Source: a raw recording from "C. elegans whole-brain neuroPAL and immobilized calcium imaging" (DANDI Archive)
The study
One of many recordings in a multi-lab collection used to ask how neuron positions vary between animals and whether neurons can be identified automatically in whole-brain imaging. NeuroPAL multicolour labels, imaged separately and not shown, let some neurons be named.

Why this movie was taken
It records unstimulated activity in a young adult C. elegans (strain OH16230) immobilized in a microfluidic chip; no stimulus is logged. The single grey panel shows GCaMP in neuronal nuclei of the head, nose left: each spot is a nucleus, brighter when its calcium is higher. Spinning-disk confocal; maximum projection of 12 planes 3 µm apart, so nuclei at different depths can overlap. About one volume per second, 200 frames, 0 to 191.3 s (raw volumes 561-760 of 1500, a stretch chosen using the authors' activity traces). Pixels 0.321 µm; cropped, binned 2x2, smoothed, fixed contrast, gamma 0.7; motion and bleaching not corrected, and the head can shift. The picture may be rotated or mirrored. Author-named neurons at mid-clip (% from left, % from top) include AVAL (40, 48), AVAR (39, 44), AVER (40, 44), RIVL (56, 44), RIVR (53, 33), SMDDL (43, 60), SMDVL (44, 37), RMEL (31, 40), ALA (43, 27), AQR (66, 60).

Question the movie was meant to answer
Without a stimulus, which head nuclei change brightness, if any, when, and are any changes shared between nuclei?

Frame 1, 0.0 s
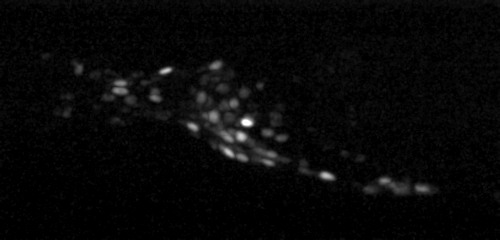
This is the head nervous system of a young adult *C. elegans*, in which neurons carry GCaMP in their nuclei. Neurons clustered behind the nose form the anterior ganglion. The larger group behind it includes the dorsal, lateral and ventral ganglia, and the sparse posterior trail is probably the retrovesicular ganglion at the start of the nerve cord. ALA, a dorsal neuron, sits at the upper edge, so the crowded, elongated lower rows are probably ventral. The neurites of the nerve ring, where these cells connect, are not visible.

When a neuron depolarizes, calcium enters through voltage-gated channels; the nuclear signal follows with a lag, so it reports sustained activity better than brief events. In other immobilized worms, AVA and AVE rise together during fictive reversals, RME tends to be active in forward states, and RIV and SMD fire around turns. The recording asks whether such coordinated states arise here without a stimulus.

At this moment brightness is uneven: one unnamed nucleus in the middle group is by far the brightest, while those near the mid-clip AVA and AVE positions are dim to moderate. Probably no strong reversal-like state is under way, but one frame cannot separate calcium from reporter expression, depth or overlap, so this is only a baseline.

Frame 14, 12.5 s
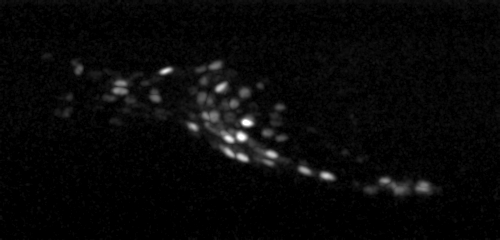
A small group of neurons becomes active together late in this interval while most of the head stays steady. From about 8.7 s, a nucleus at the named SMDVL position and one at the RIVL position brighten, as does an unnamed ventral neuron behind the main group. All three are brighter still at 12.5 s, a neuron beside ALA and the nucleus at the SMDVR position begin to join them, and the hindmost cluster rises slightly. Neighbouring nuclei hold position, so calcium entry explains this better than head movement. The SMDVL spot also changes from round to elongated, perhaps because the active nucleus overlies a dimmer one.

In other worms, RIV and SMDV are active around ventral turns, so this may be the start of a fictive ventral-turn command. RIVR shows no clear matching rise yet. Nuclei near AVA and AVE do not brighten, so no reversal-like rise precedes it here.

Earlier, by 3.8 s, several unnamed ventral-row nuclei brightened. Some sag around 8 s, as the dominant mid-group neuron does briefly, and then they climb again with the SMDVL group. That first rise without SMDVL shows the two sets can be driven separately, but the second shows they also share input.

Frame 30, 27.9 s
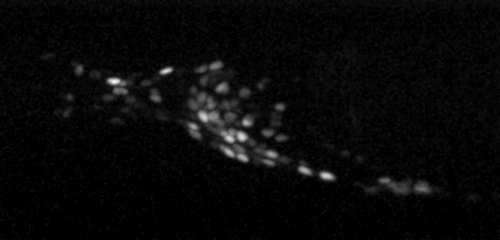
The head network switches state at the end of this interval, and the change resembles entry into a fictive reversal. The turn-related activity first persists: the nucleus at the RIVL position rises until about 20 s, the dim RIVR nucleus rises faintly with it, and SMDVL peaks at about 17 s. A rounded mid-group neuron and the neuron beside ALA also peak near 20 s. SMDVL fades from about 20 s and the dominant mid-group neuron from about 22 s, several seconds before AVA moves; several ventral-row neurons dim by 27.9 s. RIVL declines more gently.

Between 25.0 and 27.9 s, nuclei at the AVAL, AVAR and AVER positions brighten together, AVAL most clearly, along with dim neighbours and an unnamed front ventral neuron. An anterior-ganglion nucleus, rising by 23–25 s and so slightly ahead of AVAL, becomes one of the brightest. Most nuclei hold position while some rise and others fall, so neither head shift nor bleaching explains this.

In other immobilized worms, AVA and the forward-associated RME neurons are anticorrelated over long episodes [PMC13661047]. Mutual antagonism probably operates here, and the early fade suggests that forward drive weakens first, but lagging nuclear calcium cannot show which cells trigger the switch. The nucleus near RMEL only begins to dim at the end.

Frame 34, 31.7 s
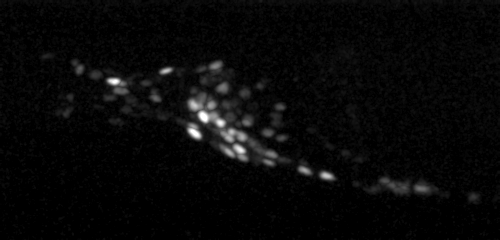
The reversal-like state strengthens and recruits more neurons over about four seconds, in a graded sequence rather than one synchronous flash. The nucleus at the AVAL position climbs fastest, nearing the display maximum by 29.8 s, and the neighbouring AVAR nucleus brightens more slowly. One unnamed neuron at the front of the ventral row follows, mainly from 29.8 s, and two more, just behind AVAL and in the mid-ventral row, are strongest at 31.7 s. The isolated hindmost neuron also rises; it may be a cord motor neuron driven by AVA, but it is unnamed.

Meanwhile several mid-group and ventral neurons keep fading, and RIVL weakens slightly, supporting the exchange between opposing groups. The bright anterior neuron simply stays high.

In other worms, AVA is coupled to other reversal neurons by synapses and gap junctions, which probably helps sustain this shared rise. The staggered brightening need not be the firing order, because nuclear calcium lags and cells differ in GCaMP expression.

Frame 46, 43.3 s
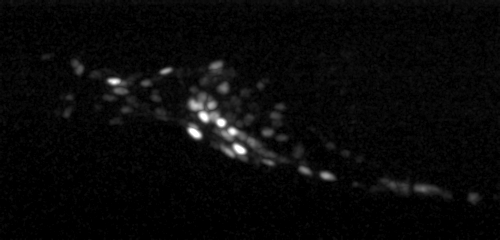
The reversal-like state now holds as a plateau instead of ending as a brief burst. Nuclei at the AVAL and AVAR positions stay bright throughout, while the two recruits, just behind AVAL and in the mid-ventral row, climb until about 35.6 s and then remain high, near the display maximum, where further rises would be hidden. Another ventral-row neuron behind them also strengthens.

The opposing group declines more slowly: several mid-group and ventral neurons fade through 43.3 s, RIVL weakens a little further, and the nucleus near RMEL dims. In other worms RME is active in forward states, so its decline fits, although this dim cell lies among others. Fading probably combines reduced calcium entry with slow clearance from the nucleus.

A faint unnamed neuron behind the main group emerges from about 39.4 s, well after the switch, suggesting late recruitment or a separate change. The hindmost neuron stays active. In other worms, recurrent excitation and gap junctions help maintain AVA activity; that is probably happening here.

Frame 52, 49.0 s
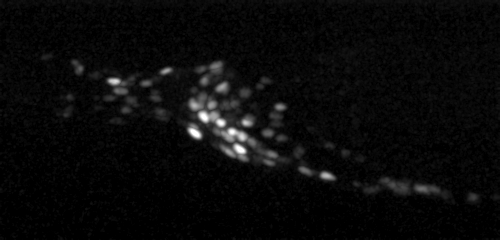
The network appears to be leaving the reversal plateau through a turn-like state. From about 47.1 s the nuclei at the RIVL and RIVR positions begin to rise, RIVL strongly and RIVR faintly, along with the nucleus at the SMDVR position, and the SMDVL nucleus strengthens by 48–49 s. Several unnamed neurons join: one in the mid-group and one in the ventral row brighten sharply between 48.1 and 49.0 s, with weaker rises near ALA and further back in the ventral row. Neighbouring nuclei keep their places, so new calcium entry explains this better than head movement.

The AVAR nucleus dims gradually and the hindmost neuron weakens slightly, while AVAL and the brightest recruits remain high. The two groups therefore overlap, perhaps partly because nuclear calcium clears slowly.

In moving worms, RIV calcium rises just before the turn that ends a reversal and stays quiet when a reversal passes straight into forward movement [PMC7338056]. The timing here fits such an exit. The opening episode shared the RIV and SMDV rise but had no reversal-like state before it within the recording, so these neurons are not tied to reversal exits alone. Whether falling AVA activity releases the turn neurons, or they help end the reversal, cannot be told here.

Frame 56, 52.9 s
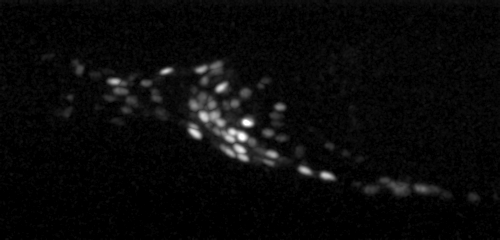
The network now completes the exchange begun at about 47 s: reversal-associated neurons decline while the opposing group takes over. Between 49.0 and 52.9 s the AVAL nucleus joins AVAR in fading, and the recruits just behind AVAL and in the mid-ventral row also dim, as does the hindmost neuron. Their shared decline supports a common loss of drive, although the incomplete fall probably reflects slow calcium clearance as well.

Meanwhile, an unnamed mid-group nucleus and a ventral-row nucleus reach near-maximal brightness by about 51 s. SMDVL, a neuron beside ALA and ventral neurons farther back rise more gradually. The mid-group neuron holds the same place as the one that dominated the opening frames, so the network is returning toward that earlier state.

RIVL and the much dimmer RIVR have stopped climbing but hold their new level, while SMDVL keeps strengthening, so the turn-associated neurons start together and then differ in how long they build. In moving worms, RIV calcium decays before forward movement resumes [PMC7338056]; no such decay is visible yet.

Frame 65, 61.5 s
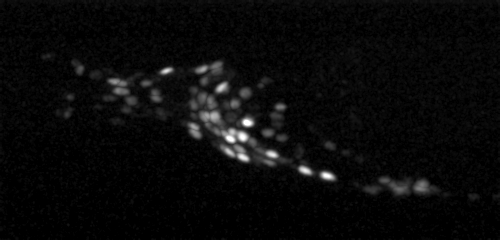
The network settles into the state opposing reversal, and the switch now reaches the anterior ganglion and the start of the nerve cord. The AVAL nucleus keeps fading, and the recruit just behind it nearly disappears into its surroundings. The mid-ventral and front-ventral recruits, the bright anterior neuron and the hindmost neuron also decline. This shared, gradual fall fits lost reversal drive followed by slow calcium clearance.

Meanwhile, another ventral-row neuron climbs to near-maximal brightness by about 57 s, and several farther back strengthen, including the two approaching the nerve cord. In the hindmost cluster, one nucleus emerges from about 55.8 s as its rearmost neighbour fades. These may be motor neurons of opposing forward and backward pools, but neither is named. A modest rise near RMEL reverses its earlier dimming, as expected if forward circuits regain activity.

SMDVL stays bright, and RIVL and the dim RIVR hold the level they reached at the exit. In moving worms, RIV activity decays before forward movement resumes [PMC7338056]. Its persistence here suggests that turn-related drive has merged into the forward-like state, perhaps because an immobilized worm gets no movement feedback that a turn has finished.

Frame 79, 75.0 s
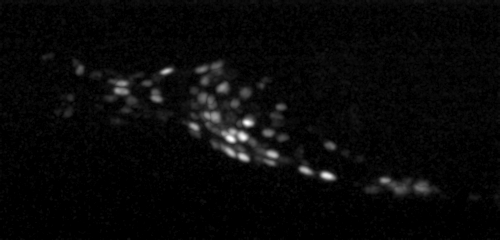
The forward-like state persists, but the head-bending neurons within it appear to change over. The nucleus at the SMDVL position stays bright until about 68 s, then fades steadily to 75 s, while a dim nucleus at the SMDDL position emerges from about 70 s. Nearby nuclei keep their places, so head movement does not explain these opposite changes. In other chip-held worms, SMDV and SMDD are anticorrelated and linked to ventral and dorsal turns [PMC13661047]. A shift from ventral toward dorsal bending drive is therefore possible here, although the SMDDL rise is small and the SMDVR-position nucleus brightens as SMDVL begins to fall.

Nuclei near AVAL and AVAR show no renewed rise, so no reversal is visible yet. The nucleus near RMEL strengthens by about half, as does the front neuron of the hindmost cluster, while its rear neighbour keeps dimming; both fit continued forward drive. The dominant mid-group neuron remains bright until it slips slightly in the last second or two, and RIVL eases as the front of the two neurons approaching the cord falls with SMDVL.

Separately, the nucleus at the AQR position roughly doubles in brightness between about 60 and 74 s, with no matching change in the motor states.

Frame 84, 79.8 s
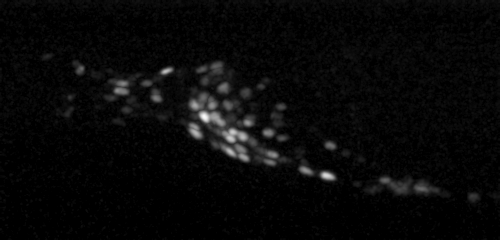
The network switches back into the reversal-like state, about 50 s after the first entry and with many of the same neurons. The nuclei at the AVAL and AVAR/AVER positions brighten from about 77 s, and AVAL again climbs fastest, becoming the brightest in the middle group by 79.8 s. The earlier recruits just behind AVAL and at the front and middle of the ventral row rise with it, as does the isolated hindmost neuron, already visible by 76.9 s. Their repeated participation supports a recurring network state and strengthens the guess that the hindmost cell receives reversal drive. One exception stands out: the anterior-ganglion neuron that rose just ahead of AVAL at the first entry stays dim, so it is not a fixed part of this state.

The dominant mid-group neuron begins fading by about 74–75 s, before AVAL clearly rises, as it did at the first entry, and ventral-row neighbours dim afterward. Weakening forward-like activity may therefore release AVA from inhibition, although lagging nuclear calcium cannot prove that order. RIVL fades with the forward-like group and RIVR stays low, so no turn burst accompanies this entry, and the small SMDDL rise does not develop further. In other worms, such switches also arise spontaneously.

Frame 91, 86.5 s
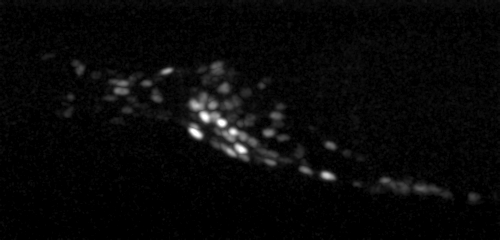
The second reversal-like state builds in a graded sequence much like the first and approaches its plateau, which suggests that a stable circuit organisation shapes it. The AVAL nucleus is already near the display maximum. The recruit just behind it and the front-ventral neuron approach that level by about 82.7 s, and the mid-ventral neuron follows by 84.6–86.5 s, a longer lag than the first time. This stagger may reflect synaptic and gap-junction spread from AVA, but cell-specific calcium entry and GCaMP expression could also produce it. The anterior-ganglion neuron prominent in the first episode remains dim, so part of the earlier ensemble is missing.

The opposing group loses activity meanwhile: the formerly dominant mid-group neuron becomes dim by 86.5 s, several ventral-row neighbours fade, and the nucleus near RMEL weakens, as in the first episode. The RIVL nucleus also dims a little, so there is no turn-like burst, while an unnamed neuron just ventral to it gradually brightens.

The faint neuron behind the main group emerges again, making its earlier late rise more likely to belong to this state. At the cord, the rear of the hindmost cluster strengthens modestly, consistent with backward motor drive.

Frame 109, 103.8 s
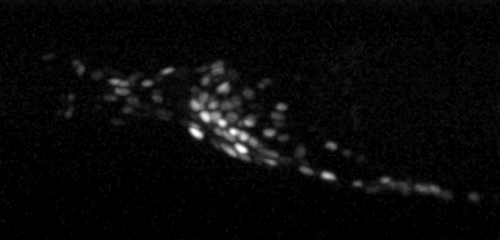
The second reversal-like state holds as a plateau for most of this interval, then begins to change through the same turn-like transition as the first. Until about 98 s, AVAL and its main recruits stay bright, while a ventral-row neuron of the opposing group fades further. The faint neuron behind the main group strengthens to about 97 s, again a late recruit to this state, and neurons just ahead of and at the rear of the hindmost cluster rise slowly too.

By 100.9 s a rounded mid-group neuron begins to rise, the same one that peaked briefly near 20 s. From about 102–103 s the formerly dominant mid-group neuron behind AVAL and a ventral-row partner climb steeply, and by 103.8 s RIVL and SMDVL brighten together, with slight rises at RIVR and SMDVR and beside ALA. AVAL dims only slightly and the recruit behind it more clearly, so turn activity again overlaps reversal activity, probably partly because nuclear calcium clears slowly.

This sequence, after a plateau of roughly similar length, suggests that the circuit links a weakening reversal to turning. In other worms, RIV rises just before a turn ends the reversal [PMC7338056], but these frames cannot show whether RIV or SMDV causes AVA to switch off.

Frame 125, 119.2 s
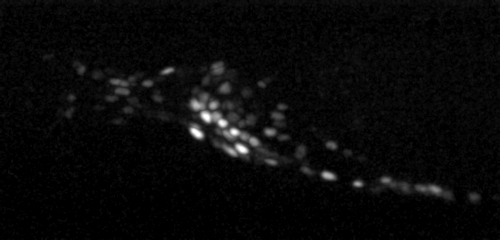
The network starts to leave the reversal-like state but falls back into it. Around 106 s the dominant mid-group neuron behind AVAL and a ventral-row neighbour peak, while the AVAL and AVAR nuclei dim briefly and the recruit just behind AVAL loses about half its signal. By 108.6–111.5 s AVAL and that recruit regain most of their brightness as the mid-group neuron fades, becoming dim by about 114 s. These opposite changes among fixed neighbours argue for competition between circuits rather than a focus shift.

The takeover stays partial. Other forward-associated ventral-row neurons rise only part of the way, and the front one of the two neurons approaching the cord does not rise at all. RIVL and SMDVL decline gradually to 119.2 s, as do neurons beside ALA and in the posterior ventral row. Thus turn-associated activity does not guarantee that a reversal ends here. In moving worms, activating AVA during a turn often aborts the turn and restarts a reversal [PMC10617738], so AVA activity recovering before opposing inhibition can suppress it is a plausible cause, though the synapses responsible are not visible.

A neuron just ahead of the hindmost cluster, already rising slowly, strengthens further from about 113 s, probably another late reversal recruit.

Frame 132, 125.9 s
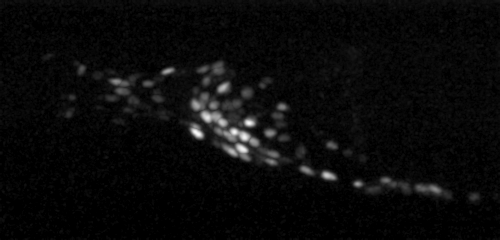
The network makes a second attempt to leave this reversal-like state, about 20 s after the exit that failed. Until about 121 s the plateau barely changes. The RIVL nucleus then begins to strengthen around 123 s, with faint rises at RIVR and SMDVR from about 122 s, and from 124 s SMDVL, the dominant mid-group neuron behind AVAL and a ventral-row neuron rise together. The mid-group cell climbs from dim to one of the brightest nuclei in about two seconds. By 125.9 s a neuron beside ALA, posterior ventral-row cells and one at the approach to the nerve cord have joined.

AVAL and, more clearly, the recruit just behind it dim from about 124–125 s, among neighbours that hold position. This reciprocal change suggests renewed competition between the circuits. The failed exit also began this way, so this pattern alone does not guarantee termination. Recruitment is broader this time, because the neuron approaching the cord did not rise in the failed attempt. In moving worms the chance of passing from reversal to turn grows with reversal length, which has been modelled as a weakening of inhibition from the reversal circuit onto the turning circuit [PMC7338056]; the long plateau may have helped in the same way, but that is a guess.

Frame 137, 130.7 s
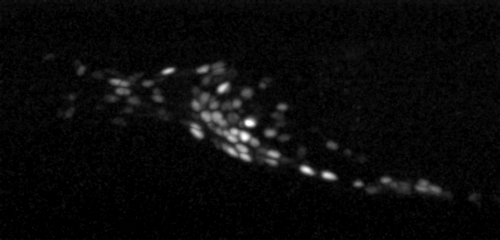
The network completes the exit this time: reversal neurons lose activity together while the opposing group keeps strengthening. Nuclei at the AVAL and AVAR positions fade steadily from 125.9 s, as do the recruit just behind AVAL and those at the front and middle of the ventral row. There is no rebound by 130.7 s, unlike in the failed exit, although continued calcium clearance could also contribute to the late fall.

The mid-group neuron behind AVAL holds near the display maximum, and SMDVL keeps brightening. RIVL has stopped rising and eases slightly but stays well above its level during the reversal plateau, and RIVR remains dim. As after the first reversal, SMDVL goes on building after RIVL has levelled off.

The switch also reaches the nerve cord. One neuron at its approach more than doubles in brightness, the one just ahead of the hindmost cluster fades, supporting its late-recruit role, and the isolated hindmost neuron weakens. At 130.7 s a nucleus in the hindmost cluster emerges, probably as forward motor drive replaces backward drive. Sustained opposing activity may prevent AVA's recurrent circuit from recovering, but the synapses responsible remain unseen.

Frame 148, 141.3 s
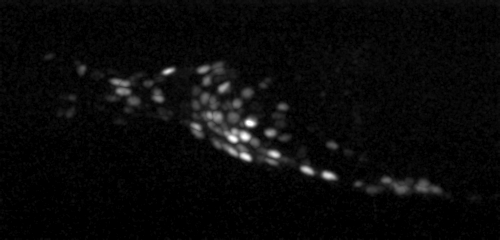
The network settles into the forward-like state, and its head-bending neurons change over as they did after the first reversal. The nucleus at the SMDVL position peaks near 131 s and fades, most clearly after about 134 s, while the one at the SMDDL position emerges around 137–139 s and is clearer by 141.3 s. The nucleus at the SMDVR position, just ventral to ALA, rises with SMDDL rather than with SMDVL, so the four SMDs do not sort simply into dorsal and ventral pairs here, unless overlap has confused that identity. This repeat still strengthens the earlier, tentative reading of a shift in head-bending drive. In other chip-held worms SMDV and SMDD are anticorrelated [PMC13661047], probably through reciprocal inhibition, though one exchange per episode does not show a rhythm.

AVAR, the recruit behind AVAL and the front- and mid-ventral recruits keep fading without rebound, as does the isolated hindmost neuron, consistent with lost reversal drive and slow calcium clearance. The dominant mid-group neuron holds, and two ventral-row neighbours strengthen by about 134 s. The nucleus near RMEL and one in the hindmost cluster also brighten, as expected of forward drive. The front of the two neurons approaching the cord eases together with SMDVL, while RIVL barely changes.

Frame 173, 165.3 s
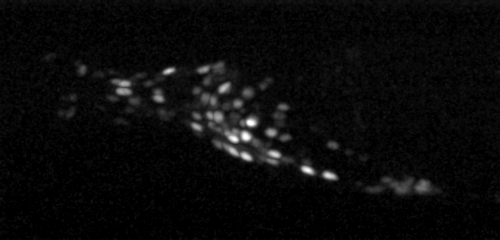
The forward-like state holds without interruption, and within it the head-bending neurons now swing in opposition. The SMDVL nucleus recovers to a peak near 151 s, dips near 158 s and rises again by 165.3 s, while SMDDL does the reverse, low near 151 s and brightest near 158 s, about 16 s after its previous peak. The neuron at the front of the pair approaching the cord follows SMDVL, and the SMDVR-position nucleus follows SMDDL. The dominant mid-group neuron and the neuron beside ALA do not share the swing, which argues against a focus wobble. SMDV cell bodies lie dorsally and SMDD cell bodies ventrally, each driving bending toward the opposite side [PMC4854516], so this is probably slow fictive alternation of ventral and dorsal bending.

Calcium left over from the reversal also drains. The nucleus near AVAR and the front- and mid-ventral recruits keep dimming, and the anterior-ganglion neuron weakens. The isolated hindmost neuron is lost by about 149 s and the one just ahead of the hindmost cluster by about 158 s. A rounded mid-group neuron flashes instead: it peaks near 146 s and fades by about 162 s, as it did near 20 s, so it is not a reversal recruit. RMEL strengthens further and RIVL stays raised.

This state has now outlasted the previous one, arguing against a fixed-period clock for the switches.

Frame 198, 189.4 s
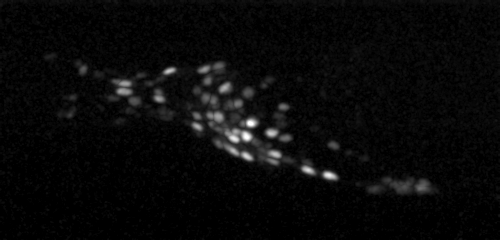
The forward-like state continues, about a minute after the exit from reversal and roughly twice as long as its predecessor, and the head-bending neurons keep alternating inside it. SMDVL peaks near 167 s, dips near 175 s and peaks again near 185 s, while SMDDL peaks near 175 s and is low near 186 s. Successive SMDVL peaks and troughs have been about 17 s apart, so a slow rhythm is nested in one sustained motor state. The front neuron approaching the cord follows SMDVL; the small SMDVR-position nucleus below ALA follows SMDDL. In other chip-held worms, SMDD and SMDV are likewise anticorrelated and faster than the AVA–RME exchange [PMC13661047]. Because the animal is immobilized, the rhythm probably comes from the circuit rather than from a moving head.

Nuclei near AVAL, AVAR and AVER show no renewed rise, so no reversal is building. The dominant mid-group neuron remains bright while reversal neurons have drained, which suggests ongoing calcium entry rather than residue. RIVL stays steady and raised. One posterior ventral-row neuron dims slightly, an unnamed neuron behind the mid-group brightens steadily, and another small mid-group nucleus flickers, which slight depth changes could produce.

With no stimulus logged, the recurring switches and this long hold fit two self-sustaining states that exclude each other. Mutual inhibition is the probable basis, and variable internal drive or noise may set when it switches.

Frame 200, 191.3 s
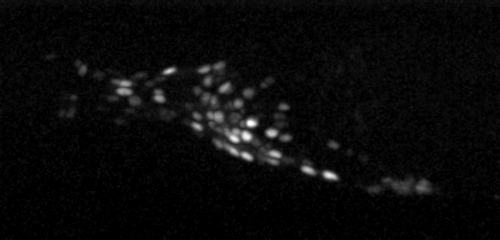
The network is still in the forward-like state when the recording ends. The dominant mid-group neuron and the bright ventral-row neurons hold their level, nuclei near AVAL, AVAR and AVER stay low, and RIVL gives no turn-like rise. Only the head-bending group moves: SMDVL and the front neuron approaching the cord dim, while SMDDL edges up and the SMDVR-position nucleus below ALA stays raised. This is the phase expected for another swing of the slow alternation, though two seconds alone could not show it.

Because no exit is seen, the roughly 65 s spent in this state is only a minimum. Across the movie, two groups of neurons exchanged activity repeatedly without a logged stimulus, and turn-associated neurons rose at both completed exits from reversal and at the failed one. RIVL then stayed raised through the forward-like periods, so it marked more than a brief turn. Mutual inhibition with recurrent excitation probably underlies the exchange. The "forward-like" label remains an inference, since the animal is immobilized and the group's brightest neurons are unnamed.

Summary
Without a logged stimulus, the head network alternated between two opposing activity states, with turn-related neurons joining at the exits. It began in a probably forward-like state: an unnamed mid-group neuron dominated while AVA was low, and RIVL and SMDVL rose from about 9 s. That neuron began to fade about 22 s, and between 25 and 28 s AVAL, AVAR and AVER brightened and recruits followed in a graded order. This reversal-like plateau gave way from about 47 s, when RIVL, SMDVL and other neurons rose; AVA then declined. The opposing state lasted until about 77 s, when AVA and most of its recruits returned. An exit at 101–107 s failed, and another completed at 124–131 s. The opposing state then held to 191.3 s, and within it SMDVL and SMDDL alternated with a period of about 17 s.

In other worms, synapses and gap junctions link AVA to its partners, and inhibition separates competing circuits. These mechanisms probably operate here, with slow nuclear calcium clearance stretching each decline. No movement was measured, so behavioural labels are inferred.

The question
The movie answers partly: shared changes are clear, but many participants are unnamed. AVAL, AVAR, AVER, several ventral recruits and the isolated hindmost neuron rose together from 25–28 and 77–80 s; a bright anterior neuron joined only the first time. An opposing mid-group neuron and ventral-row partners fell then and rose at 47–57 and 124–131 s, and the nucleus near RMEL rose more slowly with them. RIVL and SMDVL joined at both exits and at 101–107 s; RIVL then stayed raised through both later forward-like periods. RIVR, though dim, followed RIVL. SMDDL rose as SMDVL fell, while ALA showed only a slow decline. The 49.0, 79.8, 130.7 and 191.3 s frames show the main contrast. Opposite changes among fixed neighbours argue against a global artefact. Overlap, saturation, slow nuclear signals and uncorrected bleaching limit exact timing and weak changes.

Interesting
1. The exit at 101–107 s began with turn-related activity, yet AVAL recovered by 111 s. One neuron approaching the cord rose in the completed exits but not in this one. Turn recruitment may therefore bias termination without guaranteeing it. I am confident in the recovery, much less in the mechanism. Silencing RIV or SMD optogenetically, or briefly inhibiting AVA during attempts, would test this.

2. SMDVL peaked near 131, 151, 167 and 185 s and dipped near 141, 158 and 175 s, while SMDDL peaked near 142, 159 and 175 s. Steady neighbours make a focus artefact unlikely, so a slow fictive head-bending rhythm probably runs inside the forward-like state. Confidence is good in the alternation, lower in its meaning: the SMDVR-position nucleus swung with SMDDL, not SMDVL. Recording all four SMDs with and without synaptic inhibition would test it.

3. A nucleus at the AQR position is nearly absent until 30 s, doubles between 60 and 74 s, peaks near 95–100 s and then settles lower, ignoring the state switches. AQR senses oxygen in other work, so slow chip oxygen changes could drive it. The nucleus at the URXVR position, another oxygen-sensing neuron, also peaked near 100 s but did not share the steep rise. Confidence is low because depth drift could contribute. Controlled oxygen steps, *gcy-35* mutants and a reference fluorophore would help.

